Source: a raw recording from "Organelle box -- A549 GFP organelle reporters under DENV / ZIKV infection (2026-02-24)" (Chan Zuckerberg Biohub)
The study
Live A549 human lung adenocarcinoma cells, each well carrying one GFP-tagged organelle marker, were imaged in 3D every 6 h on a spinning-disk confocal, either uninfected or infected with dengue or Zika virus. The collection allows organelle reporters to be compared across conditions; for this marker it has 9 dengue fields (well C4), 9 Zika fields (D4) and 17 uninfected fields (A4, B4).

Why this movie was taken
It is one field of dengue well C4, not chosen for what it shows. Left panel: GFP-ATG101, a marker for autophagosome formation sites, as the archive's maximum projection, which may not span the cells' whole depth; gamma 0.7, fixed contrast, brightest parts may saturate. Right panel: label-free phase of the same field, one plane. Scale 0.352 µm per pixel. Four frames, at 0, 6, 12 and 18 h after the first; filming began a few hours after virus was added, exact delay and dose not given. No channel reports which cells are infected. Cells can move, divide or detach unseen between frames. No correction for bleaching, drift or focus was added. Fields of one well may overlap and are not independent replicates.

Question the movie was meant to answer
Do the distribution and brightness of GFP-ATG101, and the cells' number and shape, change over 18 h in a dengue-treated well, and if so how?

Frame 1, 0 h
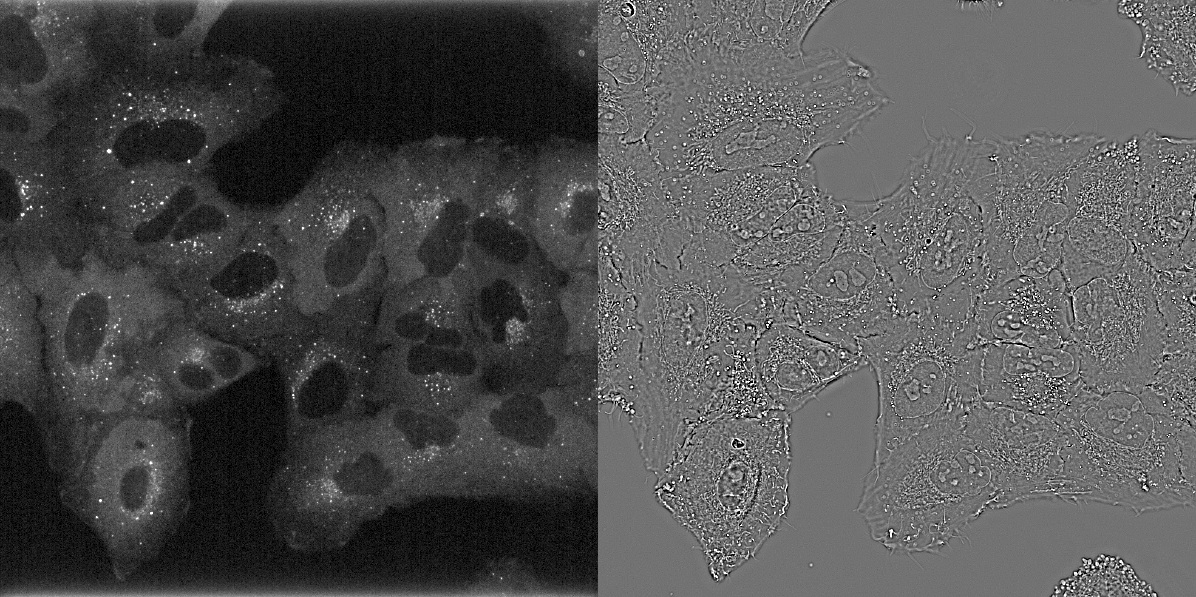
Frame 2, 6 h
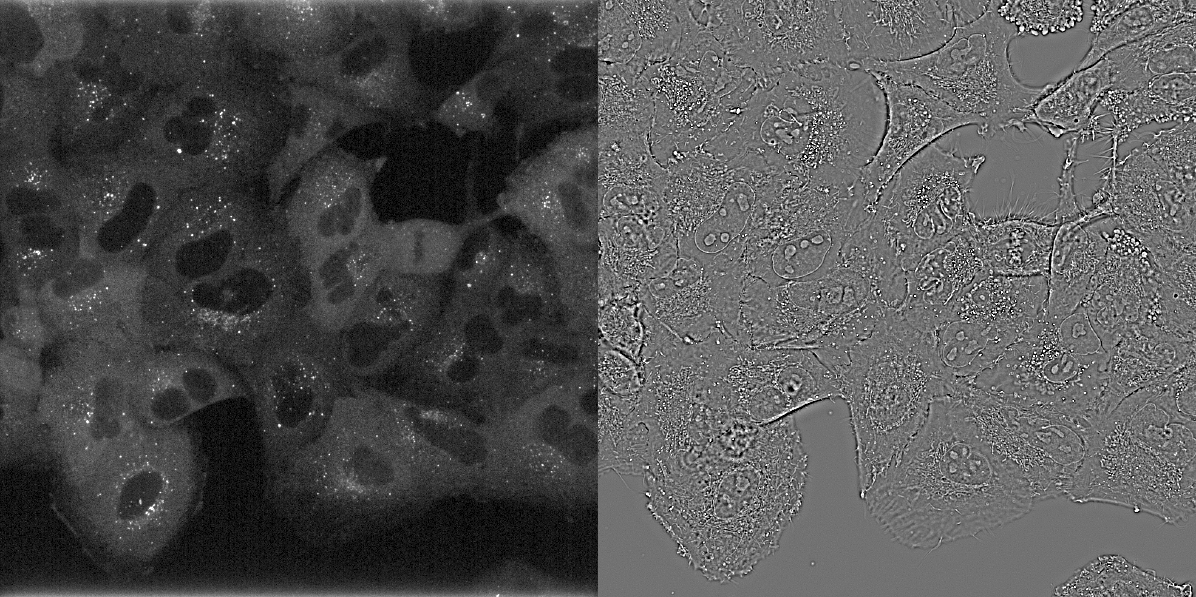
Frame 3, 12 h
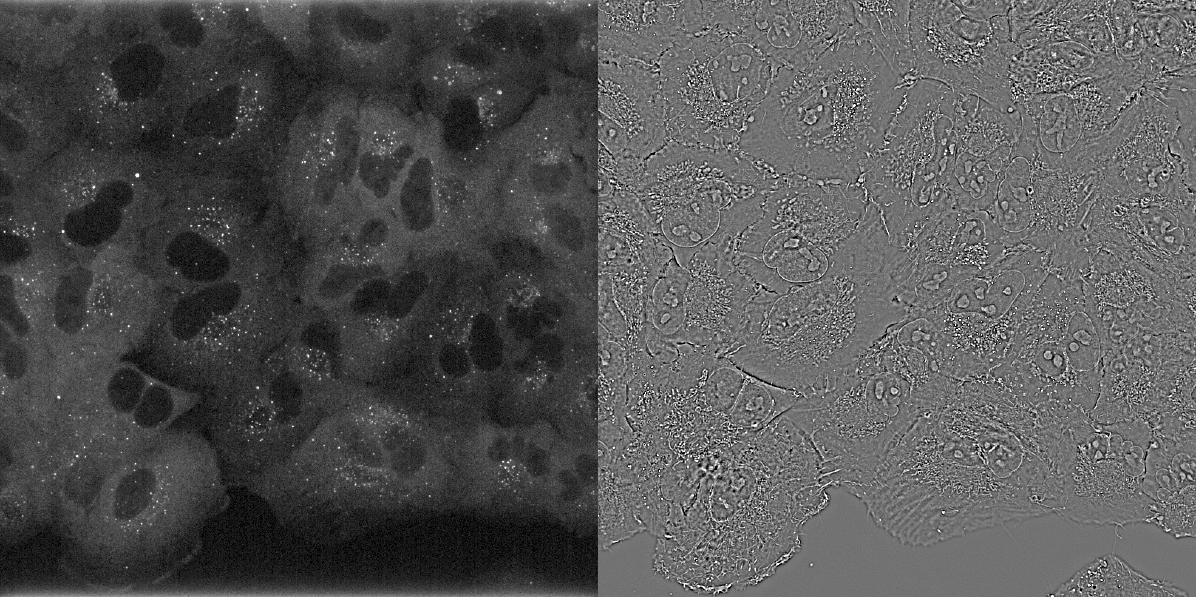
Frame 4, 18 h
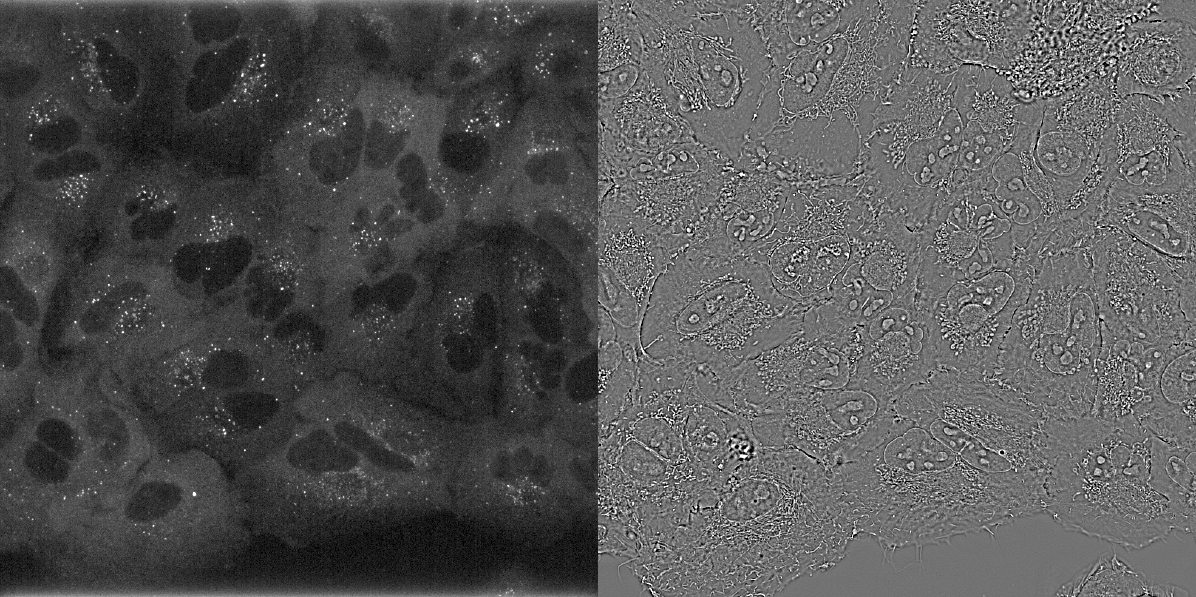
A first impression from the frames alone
Flower-like ring of small nuclear lobes around one ATG101 puncta cluster, visible in both channels. At 18 h several small nuclear profiles ring a compact puncta cluster, and phase shows a radial, petal-like texture at the same place. At 6 and 12 h smaller nuclear profiles flank puncta in roughly the same area, so the arrangement may be developing or persisting. This is more extreme than a single nuclear indentation. It could be one polylobed nucleus pulled around the centrosome by microtubules, a multi-micronucleated cell after failed or multipolar mitosis, or early nuclear fragmentation, although the cell stays flat. The nuclear geometry seems organised around the organelle centre that holds the puncta.

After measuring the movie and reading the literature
Petal-like nucleus beside one organelle hub
In a dengue-treated well, one flat living cell has a nucleus that looks split into petal-like lobes fanned around a single cluster of autophagy-marker dots, but milder lobed nuclei also occur without virus and these movies do not show that dengue causes it.

What was not testable comes first. No channel marks DNA, centrosome, Golgi or infection, and the full stack is unavailable, so cause and lobe connections are untested. The counts do not show a dengue effect.

The structure itself is real, in one cell at one time point. At 18 h a flat cell in the bright patch has four or five nuclear lobes spread like a fan around a granule-rimmed disc about 10 µm wide, with a compact group of ATG101 puncta over that disc. Phase shows a rim around each lobe and nucleolus-like bodies in several. GFP shows the lobes as dark profiles (0.089-0.142 against 0.171-0.184 in cytoplasm) with cytoplasm-bright slits between them. Ten puncta lie in the disc and none in small sampled areas of lobe or open cytoplasm; one lies in a slit. It is an open fan, not a closed ring. Common convergence and similar cytoplasm argue against overlapping cells; rims and nucleoli argue against apoptosis. Maximum projection could make joined lobes look separate, or puncta above the nucleus look enclosed, but would not create lobe rims in the single-plane phase image.

Development is uncertain: two profiles flank one cluster there at 12 h, and a cleft nucleus and a metaphase cell are near at 6 h. GFP level does not identify the ancestor.

Milder forms recur. Multi-profile nuclei appear in 3 of 5 other movies, one of them uninfected. Shuffled patches around puncta gave lobed nuclei in 9/20 dengue, 8/10 Zika and 8/38 uninfected. Pooled infection gives p=0.005, driven by one Zika field; dengue alone gives p=0.07, and p=0.37 against dense uninfected fields. The other dengue field gives 2/7, close to uninfected. Multi-profile nuclei were 1/20 dengue and 1/38 uninfected. Patches are not independent, 28 of 96 were excluded by judgement, and I had seen the fields. The failed segmentation showed rises in dense uninfected fields too.

My explanation is a polylobed nucleus moulded around the cell's organelle centre (0.65); a dengue contribution is possible (0.3). The nearest paper opened, PMC8699624, shows Zika and dengue-2 toroidal viroplasms, with centrosome, Golgi and a bean-shaped nucleus described for Zika. Virus-free routes are also published: vimentin-dependent dysmorphia in A549 (PMC11647624) and doughnut nuclei after faulty mitotic exit (PMC7072206). The record reports no findings. What is left as new is only a more extreme, multi-lobed shape in one live cell of unknown infection.

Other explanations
These overlap, so probabilities do not sum to 1.
1) Defective mitotic exit or micronucleation as the way the lobes arose, about 0.4. For: metaphase cell nearby at 6 h; in ZIKV_2 at 6 h two adjacent cells that could be sisters have multiple profiles; TPX2 excess gives doughnut nuclei around centrosome/Golgi (PMC7072206). Against: a cleft nucleus with no visible mitosis also exists at 6 h; lineage unproven; no multipolar spindle seen.
2) Dengue viroplasm pressing on the nucleus, about 0.2. For: published geometry and the Zika field. Against: dengue counts above; disc GFP barely below cytoplasm (0.161); uninfected examples.
3) Ordinary A549 nuclear dysmorphia, perhaps with crowding, about 0.5. For: uninfected2_2 5/11; vimentin-dependent TGFβ-induced dysmorphia in A549 (PMC11647624). Against: nothing decisive; the 0/12 sparse control does not separate crowding from virus, and vimentin was not imaged here.
4) Overlapping ordinary nuclei of several cells, about 0.08. Against: small lobes, common convergence point, similar bright cytoplasm. The stack is needed.
5) Apoptotic fragmentation, about 0.05. Against: flat cell, intact rims and nucleoli.
6) Projection artefact as the whole cause, about 0.03: the lobes have rims in single-plane phase as well as GFP shadows. Projection could, however, make joined lobes look separate, or puncta above or below the nucleus look enclosed.

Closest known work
Nearest, opened by passages: PMC8699624. ZIKV forms a toroidal viroplasm with centrosome and Golgi MTOC associated, nucleus typically bean-like; ZIKV Puerto Rico and DENV-2 form similar toroids, DENV appearing slower. Same: organelle hub in a nuclear concavity, about a day. Differs: SNB19 cells stained for ER and viral proteins; one concavity rather than petals in the passages read; no ATG101. Left as new: only the more extreme multi-lobed shape, with ATG101 puncta, in one live A549 cell of unknown infection.
PMC13288479 (opened): ZIKV/WNV replication vesicles cluster at the MTOC in A549 within a vimentin cage; no match on nuclear-shape words.
PMC10754076 (opened): flavivirus (including DENV) perinuclear replication compartments of 50-300 µm2; nuclear lobing not mentioned in the passages.
PMC13517270 (opened): NS3 alone makes a compartment-like structure; no petal nuclei in the passages.
PMC7072206 (opened): TPX2 excess, doughnut nuclei around centrosome/Golgi at mitotic exit, no virus.
PMC11647624 (opened): vimentin accumulates at nuclear concavities in MDA-MB-231 (about 20% lobulated) and is needed for TGFβ-induced dysmorphia in A549, no virus.
PMC5303270 (abstract; opened, no match on nuclear words): ZIKV supernumerary centriolar foci.
PMC12968617 (abstract only): DENV/ZIKV vimentin cage.

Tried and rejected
Automatic nuclear segmentation by GFP exclusion and solidity failed its own control: it caught cell borders and did not outline the flower as one lobed object. Its numbers, for completeness, go against a virus-specific rise: fraction with solidity <0.85 from 0 to 18 h was DENV_7 0.44 to 0.55, DENV_3 0.27 to 0.43, ZIKV_2 0.33 to 0.57, uninfected1_3 0.17 to 0.39, uninfected2_2 0.21 to 0.42, uninfected1_8 0.43 to 0.06. Not used for or against.
Lineage by GFP level: neighbouring bright cells are too alike. GFP-depleted viroplasm core: only slight depletion (0.161, lower part 0.148, against 0.171-0.184), not diagnostic. No time course of lobed patches was scored. The random patch sample did not include the flower among its multi-profile patches. A last search, on dengue and polylobed nuclei, was refused for lack of budget.

